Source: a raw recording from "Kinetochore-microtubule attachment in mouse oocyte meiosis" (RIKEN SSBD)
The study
The authors ask how the stability of kinetochore-microtubule attachments is regulated in space and time during meiosis I in mouse oocytes, and how this relates to bivalent stretching, Aurora B/C kinase and PP2A-B56 phosphatase.

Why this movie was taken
It is one of several similar recordings following inner and outer kinetochore markers; the folder name says the first 5 h of meiosis I, but the stage at the first frame is not recorded. One oocyte expresses Hec1-mEGFP (green, outer kinetochore) and tdTomato-CENP-C (magenta, inner kinetochore). 'Nuf' in the file name is not explained, and no treatment is stated. Left: confocal fluorescence, maximum projection of 17 planes 1.5 µm apart, so depth is lost and objects can overlap. Right: transmitted light, middle plane only. 14 frames about 19.5 min apart, 0 to 253.3 min; 2 are missing and black. Field 27 µm, 0.060 µm per pixel. Smoothed, gamma 0.8, one fixed contrast per channel, so a weak channel can show mostly background; bleaching uncorrected. Whole-field jumps are probably microscope re-centring.

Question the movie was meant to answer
Where are the inner and outer kinetochore markers, and how do their signals, positions and spacing change, if at all, over these hours?

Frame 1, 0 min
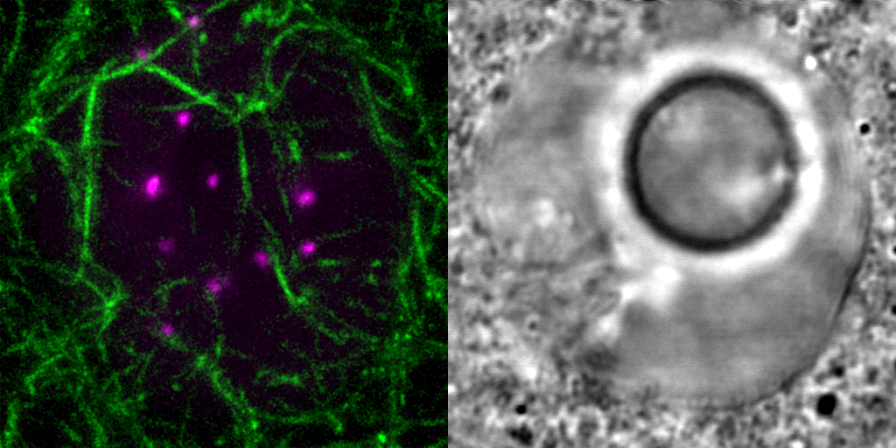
This mouse oocyte is still in prophase I arrest, or only just leaving it: its nucleus, the germinal vesicle, is a smooth, granule-free compartment with a clear rim on one side and a large round nucleolus, about 10 µm across. Inside are 20 bivalents, each a pair of homologous chromosomes held together by crossovers. Each homologue's two sister kinetochores normally act as one unit, giving 40 attachment sites. CENP-C marks the chromatin-bound inner kinetochore; Hec1, part of the Ndc80 complex, is the outer kinetochore's microtubule-gripping arm.

CENP-C sits in about 11 compact foci within the nuclear area, with a faint nucleoplasmic haze. That is far fewer than 40, probably because centromeres are clustered, though overlap or missed planes could contribute. Hec1 is not clearly detectable on these foci, except for two near the nuclear margin that coincide with a filament in this projection. Instead it lines long cytoplasmic filaments around the nucleus, most likely microtubules, which Ndc80 binds directly; expressed Hec1 may also bundle them. Strands crossing the nucleus probably lie above or below it in this projection.

The nuclear envelope thus apparently still keeps Hec1 and microtubules away from the chromosomes. After its breakdown, a spindle normally assembles and stretches the bivalents. The recording asks when Hec1 joins CENP-C, and whether their separation changes as attachments, tuned by Aurora B/C and PP2A-B56, stabilise.

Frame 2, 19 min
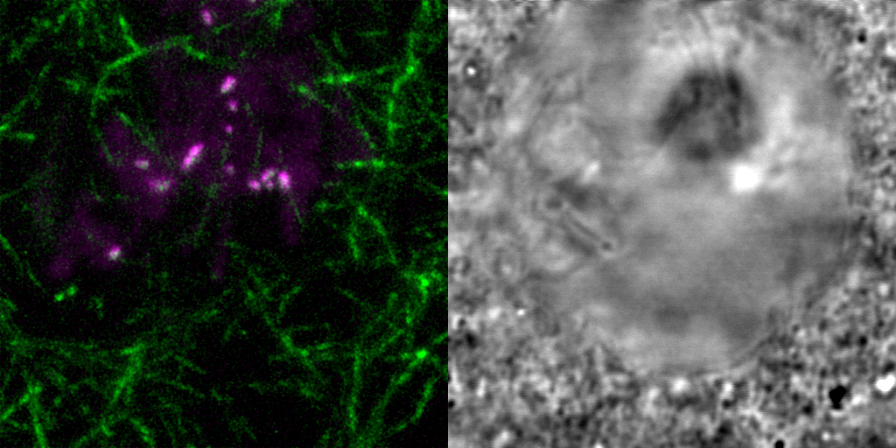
The oocyte has left prophase arrest: germinal vesicle breakdown has very probably happened within these 19 minutes. The sharp nuclear rim is gone, and the 10 µm nucleolus has collapsed to an irregular mass about 6 µm wide, as expected when rising CDK1 activity disassembles both. Organelles have not yet filled the former nuclear space, which stays largely granule-free, so breakdown is probably recent.

Hec1 now overlaps most CENP-C foci, where none was detectable before. Outer kinetochores are therefore assembling on the inner ones, probably because Hec1 can now reach the chromosomes and CDK1 and Aurora kinases promote its recruitment. The foci, still well short of 40, sit closer together, and the CENP-C haze has gathered into lobed patches around them, probably condensing chromosomes drawing together around the nucleolar remnant.

The long Hec1-coated filaments have given way to shorter, scattered ones, suggesting that the interphase microtubule array is being remodelled. Faint strands lie among the chromosomes, but no spindle or stretched bivalents can be recognised yet.

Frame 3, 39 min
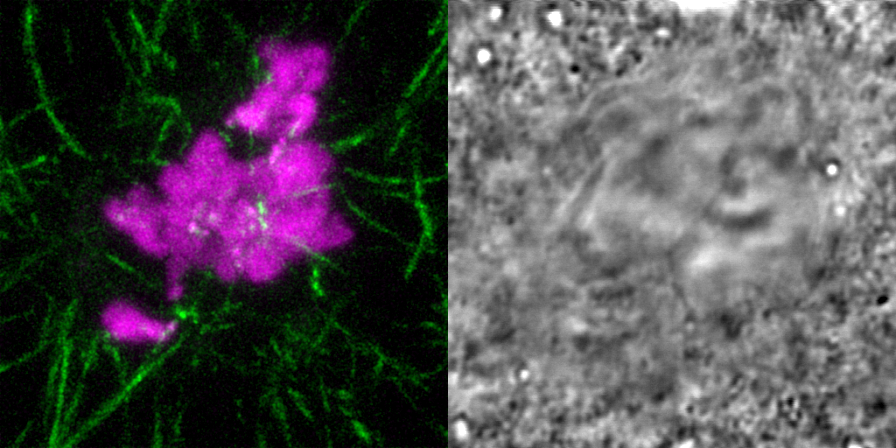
The chromosomes have condensed and gathered into a lobed mass about 15 µm across, with one outlying group, and their arms now carry abundant CENP-C. This supports the earlier reading of the faint patches as condensing chromatin. Compaction alone probably cannot explain so steep a rise: expressed CENP-C, which can bind DNA and nucleosomes, may be accumulating beyond the centromeres. Other oocytes of this series show arms just as heavily coated soon after nuclear breakdown, so a shift in focus is unlikely to be the main cause. The arm signal largely hides the inner kinetochores, so their number and spacing cannot be judged.

Hec1 remains in a few small spots within the mass, plausibly outer kinetochores; the brightest short rods could instead be microtubule segments. A faint diffuse Hec1 signal also now surrounds the chromosomes, where the former nuclear interior had been dark at 19 min. It is plausibly on short microtubules assembling near the chromosomes, though unbound Hec1 could contribute.

Organelles have advanced into the former nuclear space, leaving a clear zone roughly 16 µm wide, and the nucleolar remnant is no longer recognisable, both consistent with continuing post-breakdown reorganisation. Hec1-lined filaments now reach and overlap the chromosomes, but no bipolar spindle or clearly stretched bivalents are visible.

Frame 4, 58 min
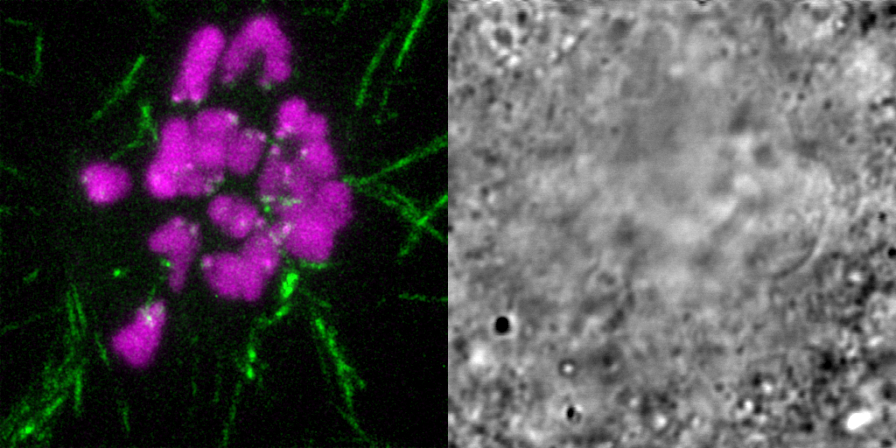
The condensed chromosomes are resolving into separate bodies, as expected in prometaphase I when compaction and loss of tangles between neighbours individualise bivalents. The lobed mass has opened into rods, rounded bodies and an arch, with dark gaps between them; some remain grouped or overlapped. CENP-C still coats whole arms, supporting a chromosome-wide pool of the expressed protein.

Small spots enriched in Hec1, several also brighter in CENP-C, now sit at the ends or edges of many bodies, fitting mouse chromosomes, whose centromeres are near one end. The arch is probably one bivalent joined by a distal crossover, its kinetochores at the two free tips about 2 µm apart. A neighbouring rod has two spots side by side at one end. In both, the kinetochores face the cluster's interior rather than opposite ways, so these bivalents are not yet stretched.

Hec1-coated filaments remain mostly peripheral, some approaching the chromosomes, without a recognisable bipolar spindle. Inner-outer kinetochore spacing cannot be measured here.

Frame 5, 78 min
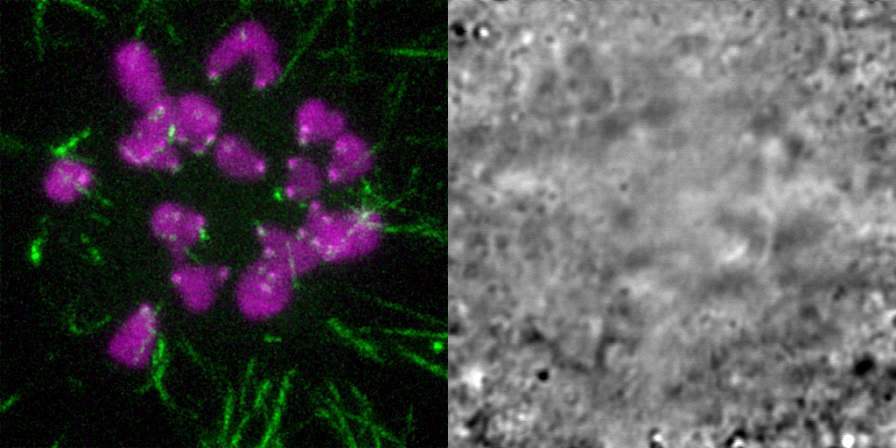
The bivalents are moving apart and outward, giving a loose ring about 20 µm wide around a chromosome-poor centre. Many visible kinetochores face that centre, with their arms outside. In other mouse oocyte studies, microtubules first form a spherical spindle, and chromosomes travel along its surface to the rim of the future equator, forming a "prometaphase belt" [PMC12457643]; something similar is probably happening here. A faint diffuse Hec1 signal fills the ring's centre and fades outward over about 10 µm, fitting such a microtubule ball, but no clear filaments are resolved in it and unbound Hec1 could contribute.

Individual bivalents are now shorter or rounder and better separated, consistent with continued compaction. Their kinetochores stand out more because arm CENP-C has dimmed by about a quarter while the centromeric foci have not; bleaching should dim both, so CENP-C is probably leaving the arms. Several bodies carry two CENP-C foci with little or modest Hec1, roughly 1.5–3 µm apart. Most pairs lie on one side of the bivalent, including the arch's inward-facing tips, now slightly wider apart; a central oval body has foci nearer opposite ends. Clear, widespread stretching is therefore still absent.

Bright Hec1-lined filaments remain mainly outside the ring, though some touch or overlap bivalents; this alone does not demonstrate kinetochore attachment.

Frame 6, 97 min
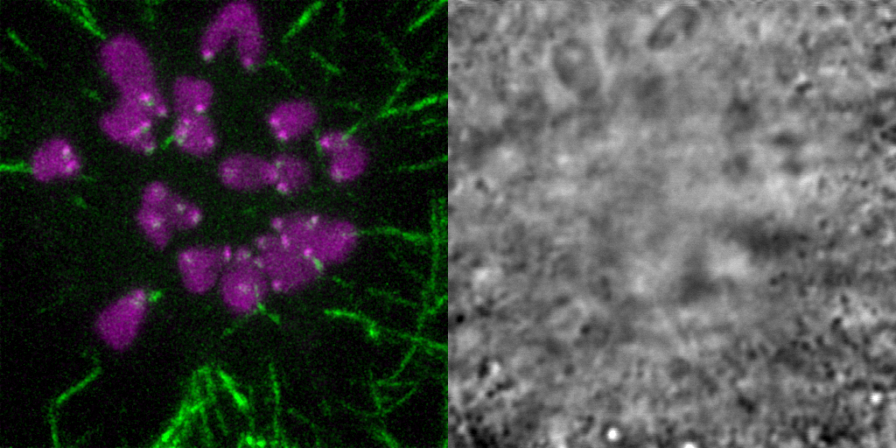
The bivalents remain in the early belt-like stage: the loose ring persists but has stopped widening. Most bodies keep their relative places, while the central oval bivalent has moved roughly 2 µm inward to meet a neighbour, so some are still being repositioned individually, probably by short-lived or lateral microtubule contacts.

Kinetochores are easier to distinguish as arm CENP-C fades further, especially in the crowded group, where several separate foci are visible, many facing the ring's interior. Hec1 is weak but present at most separable foci and largely overlaps CENP-C. Once a shift shared by all kinetochores, probably an imaging misalignment, is set aside, Hec1 lies on average about 0.07 µm farther from the bivalent's body than CENP-C. That is the order expected of an outer kinetochore layer, but few kinetochores are isolated enough to measure. The arch's inward-facing tips are now about 2.6 µm apart, no wider than before, so their earlier widening did not continue. Sustained stretching, which would suggest opposing pulls on the homologues, is still not evident.

Short Hec1-rich rods abut a few kinetochore regions, possibly microtubule contacts, but projection overlap prevents calling them end-on attachments. Longer filaments remain outside the ring; some converge toward it, without forming recognisable spindle poles.

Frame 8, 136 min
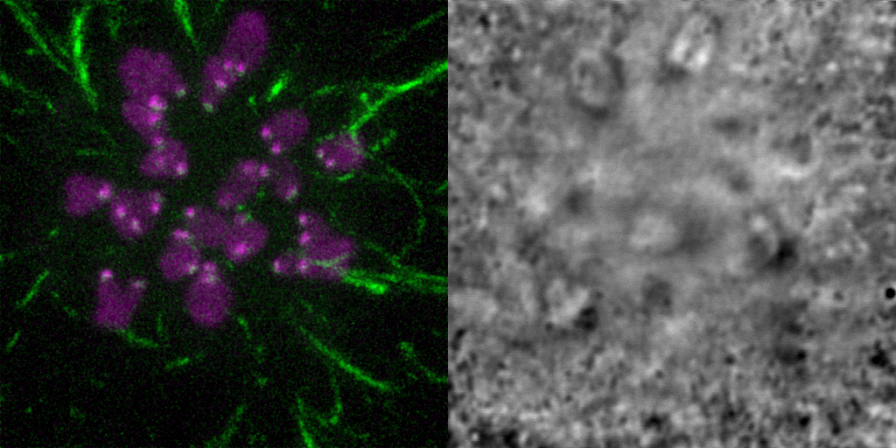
The oocyte is still in prometaphase I, and its bivalents have been substantially rearranged without lining up on a plate. The crowded group has opened into more distinct bodies, and several bivalents now occupy the ring's formerly emptier interior, leaving a smaller gap higher up. Microtubules probably slide and rotate individual bivalents, although tilting of the whole belt in this projection could also fill its centre. With a missed time point, many identities are uncertain, including the arch's.

CENP-C foci stand out further: the arms have lost more than a quarter of their signal since 97 min while the foci have kept theirs, so the loss is selective and bleaching cannot be its main cause. The outlying bivalent opposite the arch's former position now shows two kinetochore-tipped prongs about 2 µm apart, both facing the cluster, probably revealed by rotation. Elsewhere, an elongated bivalent has foci near opposite ends, roughly 2.5–3 µm apart, but such spacing was already present, so sustained stretching is not established.

Nearly every separable CENP-C focus carries a weak Hec1 spot, no brighter than before; any outward offset of Hec1 is at the limit of detection here. Its bright filaments stay mainly peripheral. The diffuse Hec1 zone among the chromosomes remains roughly round, and no bipolar spindle is recognisable.

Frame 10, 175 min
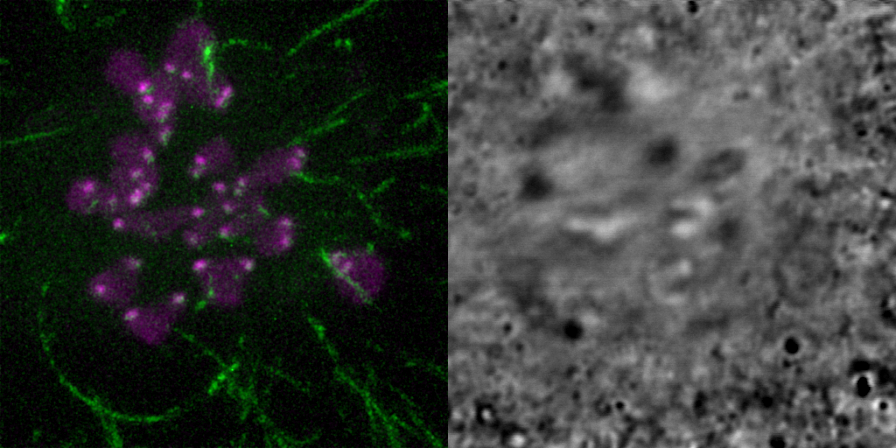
Some homologues now appear to be pulled in opposite directions, giving the first good candidates for stretched bivalents, though most bivalents are not yet stretched. Near the cluster's centre, a thin, faint body carries CENP-C foci near its opposite ends, about 4.8 µm apart, well beyond earlier pairs; a matching elongated body in transmitted light makes chance overlap less likely. A second body to one side spans roughly 3.5–4 µm. The two lie along broadly similar directions, suggesting that microtubules are beginning to act along a shared spindle axis. In other work on oocytes, chromosomes in the inner part of the spindle stretch before outer ones [PMC12457643], which fits a central first pair. Lower in the cluster, several bivalents still have both kinetochores on one side, about 2.5–3 µm apart, so biorientation is probably uneven.

Hec1 spots sit beside or over most CENP-C foci. They are no brighter than before but are easier to see, and they lie slightly outward of CENP-C on average, by about 0.04 µm. The central organelle-poor region looks smooth and faintly streaked, and a faint diffuse Hec1 signal fills it, plausibly the spindle, without focused poles. The bright filaments outside it cover about half the area they did at 136 min, so that array is probably being dismantled; one crosses the outlying bivalent, possibly only in projection.

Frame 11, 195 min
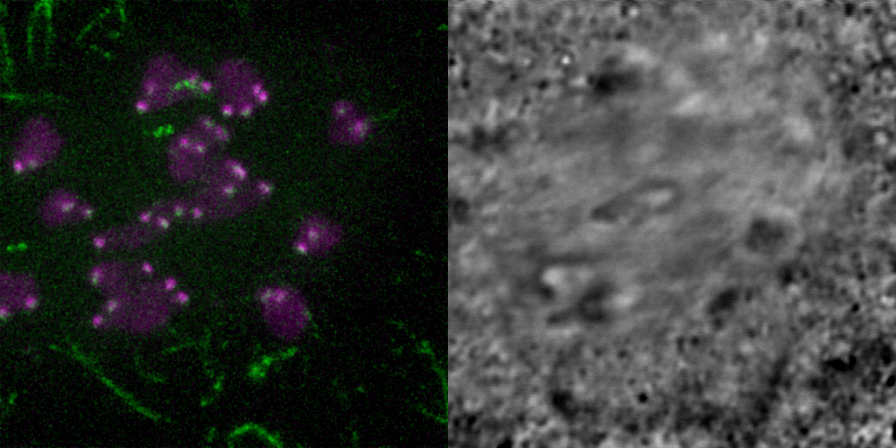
The spindle is probably becoming more bipolar, but its bivalents are scattered rather than gathered on a plate. Transmitted light shows a broader organelle-poor zone with fine streaks running along one diagonal, and the central elongated bodies lie along that same diagonal, strengthening the case for a shared axis. The diffuse Hec1 signal fills this zone but runs out of view at one side, so its length and poles cannot be judged. Two neighbouring candidates carry CENP-C foci about 4–4.5 µm apart near opposite ends; an upper bivalent has foci about 4 µm apart in a similar orientation. This is comparable with the best earlier pair, so stretching has persisted without clearly increasing.

Meanwhile, several rounded bivalents have separated toward the two ends of that axis, most of them roughly 7–11 µm from the cluster's centre, with close kinetochore pairs often on one side. They are probably not bioriented; spindle elongation or rotation could have carried them apart.

Hec1 marks nearly all CENP-C foci as small, overlapping or adjacent spots, on average only about 0.04 µm outward of CENP-C. Bright Hec1-lined filaments around the chromosomes are sparser again, continuing the decline since 136 min, so microtubule reorganisation is more likely than re-centring alone.

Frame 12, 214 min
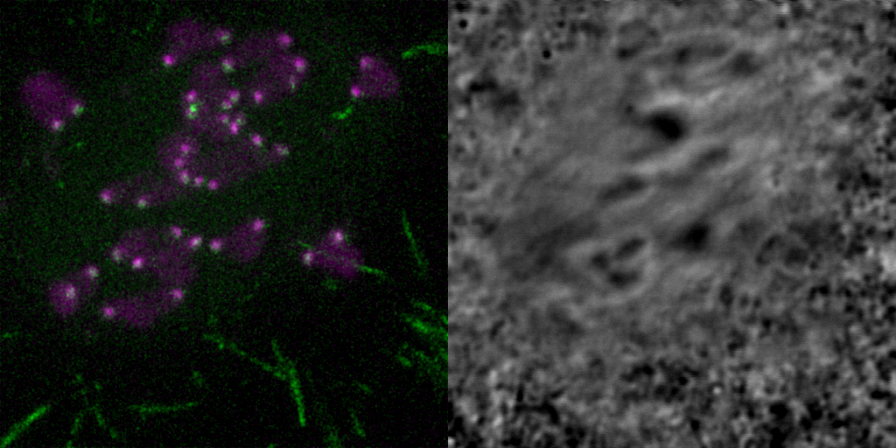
The bivalents are congressing: several that were scattered have joined a loose, oblique band across the organelle-poor zone, leaving three clear outliers. A bipolar spindle is now well supported: the diffuse Hec1 signal fills an elongated zone about 25 by 16 µm, its long axis close to the diagonal streaks in transmitted light and to several short chromosome bodies. In another study of mouse oocytes, a stable bipolar spindle formed 3.4 ± 1.3 h after nuclear envelope breakdown [PMC7253481], close to the timing here. This is not yet a tight plate.

Biorientation is probably spreading too. In the upper and lower band, several likely pairs of CENP-C foci lie roughly 3–4.5 µm apart along similar diagonals, and a body beside the lower group has foci at opposite ends, about 2.8 µm apart. Maximum separation has not clearly grown, so more homologues, rather than harder-pulled ones, may be under tension; crowding makes pairings uncertain. The outliers still turn both kinetochores toward the band, 1.6–2.2 µm apart, and appear unstretched.

Hec1 spots overlap or flank nearly all CENP-C foci without a clear offset here. Bright peripheral filaments are now few; one overlaps the lower outlier, which does not establish attachment.

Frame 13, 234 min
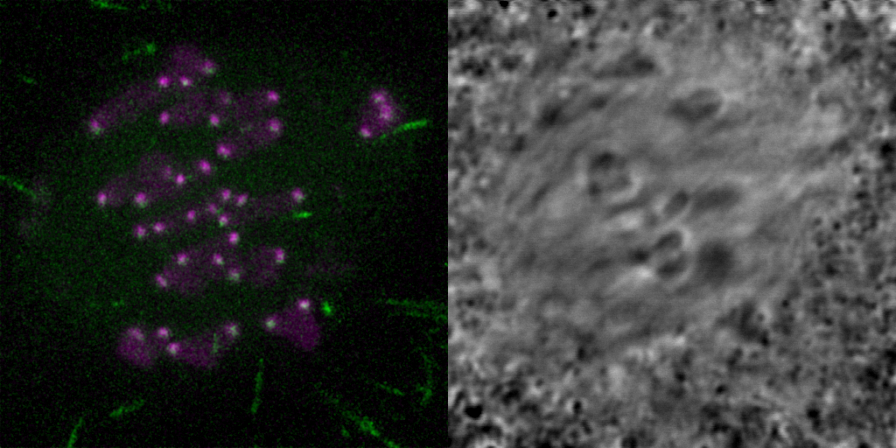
Biorientation has become widespread: most bivalents in the band now lie nearly parallel, along the same diagonal as the spindle streaks in transmitted light. The diffuse Hec1 signal again fills an elongated zone, about 24 by 17 µm, whose long axis matches those streaks within a few degrees, so the spindle is bipolar in outline though its poles are not focused in this marker. Many bivalents carry likely pairs of CENP-C foci at opposite ends, mostly 3–4.5 µm apart and up to about 4.9 µm in slender bodies. The maximum still matches the 175-minute pair, so stretching has spread among bivalents more than it has increased in any one. Opposing microtubule pulls on homologues joined by crossovers would explain this, with correctly tensioned attachments probably being retained.

Congression is incomplete. Neighbouring bivalents remain offset along the axis, and a few lie beyond the main band. At least two outliers keep their kinetochores on the side facing it, one pair about 2.3 µm apart.

About 35–40 CENP-C foci can now be separated, near the expected 40, and the clearest all carry Hec1. Its outward offset is small, about 0.03 µm on average, and not secure. Few bright filaments remain, all peripheral.

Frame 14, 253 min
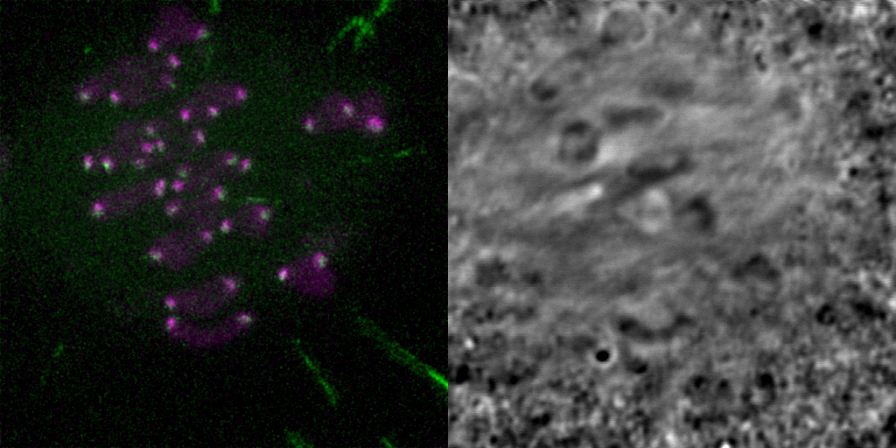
The last stragglers are being brought into biorientation, while congression remains incomplete. At the lower end of the band, the rounded bivalent whose kinetochores sat close together has probably become the arched body, its CENP-C foci now at opposite tips, about 4.6 µm apart. Its neighbour lies parallel, spanning about 3.8 µm. The upper outlier has also elongated from a compact cluster of foci to about 4 µm, though it may contain overlapping bivalents. The lower outlier still turns both kinetochores toward the band, about 2.4 µm apart, so it is probably not yet bioriented.

Most other likely pairs remain 3–4.5 µm apart. Bivalents, transmitted-light streaks and the elongated diffuse Hec1 zone, about 23 by 16 µm, have together swung to a shallower angle, suggesting the spindle rotated or tilted as a unit.

Hec1 persists at essentially every clear CENP-C focus, at a brightness little changed since 58 min. Setting aside a shift common to all kinetochores, Hec1 lies about 0.05–0.09 µm farther out than CENP-C on average, so the outer layer faces away from the bivalent's body. Over the recording, Hec1 joined the inner kinetochores early, whereas widespread homologue separation came hours later; inner–outer spacing shows no clear trend and is too small to follow at single kinetochores. The movie ends before a tight plate or anaphase.

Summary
In meiosis I, each bivalent's two homologues must attach to opposite spindle poles, while crossovers hold them together against the pull. At 0 min the germinal vesicle was intact: CENP-C marked about 11 foci inside it, while Hec1 lined cytoplasmic filaments, probably microtubules. By 19 min the nuclear rim was lost, the nucleolus was collapsing and Hec1 overlapped most CENP-C foci, so outer kinetochores were assembling once the chromosomes became accessible. Chromosomes condensed into a lobed mass by 39 min, separated into bivalents by 58 min and spread into a loose ring at 78–97 min, many kinetochores facing inward around a diffuse Hec1 zone. By 136 min bivalents had partly filled the ring.

Good candidates for stretched bivalents appeared at 175 min, as bright peripheral Hec1 filaments began to disappear. Streaks in transmitted light suggested a spindle axis from 195 min. By 214 min the diffuse Hec1 zone was elongated, about 25 by 16 µm, close to that axis, and a loose band had formed. Apparent biorientation was widespread at 234–253 min. Neither a tight plate nor anaphase was reached.

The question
This movie answers the question partly. CENP-C marks centromeric foci throughout, joined at 39 min by strong chromosome-arm signal that later falls four- to fivefold; from 78 min the foci keep their contrast as the arms fade, so bleaching alone cannot explain the loss. Hec1 is not clearly detectable at most foci at 0 min, overlaps most at 19 min, and persists as small spots of roughly steady brightness from 58 to 253 min; arm signal obscures many at 39–58 min. Likely homologous pairs go from about 1.5–3 µm apart, often on one side (58–136 min), to mostly 3–4.5 µm, at opposite ends (214–253 min). Pairing is uncertain in projection. Once a shift shared by all kinetochores, about 0.15 µm and probably optical, is set aside, Hec1 averages roughly 0.02–0.09 µm outward of CENP-C from 78 min, though not securely at every time. It shows no clear trend, and projection makes it a minimum. Attachment stability is not resolved, and 117 and 156 min are missing.

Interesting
1. CENP-C coats chromosome arms after nuclear breakdown, then leaves them while centromeres keep theirs. Excess expressed protein may bind condensed chromatin, then be released or degraded. The coating and its selective loss are clear, and another oocyte repeats both; the cause is uncertain. Endogenously tagged CENP-C, a dose series and photobleaching recovery would test this.

2. Hec1 shifts from bright cytoplasmic filaments to a faint zone that matches the spindle in position and orientation. Filament cover falls from about 7% of the area outside the chromosomes at 136 min to under 1% at 234–253 min, also in another oocyte. Expressed Hec1 may bind stable cytoplasmic microtubules that are dismantled as the spindle grows. The diffuse signal may be Hec1 on dense, fine spindle microtubules or unbound protein where organelles are excluded. The change is clear, its basis less so. Tubulin co-imaging, nocodazole and a microtubule-binding Hec1 mutant would separate these.

3. Stretching spreads among bivalents while the longest pairs stay near 4–5 µm, and it precedes tight alignment. Each bivalent may biorient separately, then reach a limit set by force balance and chromatin stiffness. I am moderately confident of the spread, less of the limit. Three-dimensional tracking at shorter intervals, cold-stable microtubule assays and altered Aurora B/C or PP2A-B56 activity would test whether stretching marks stable attachment.

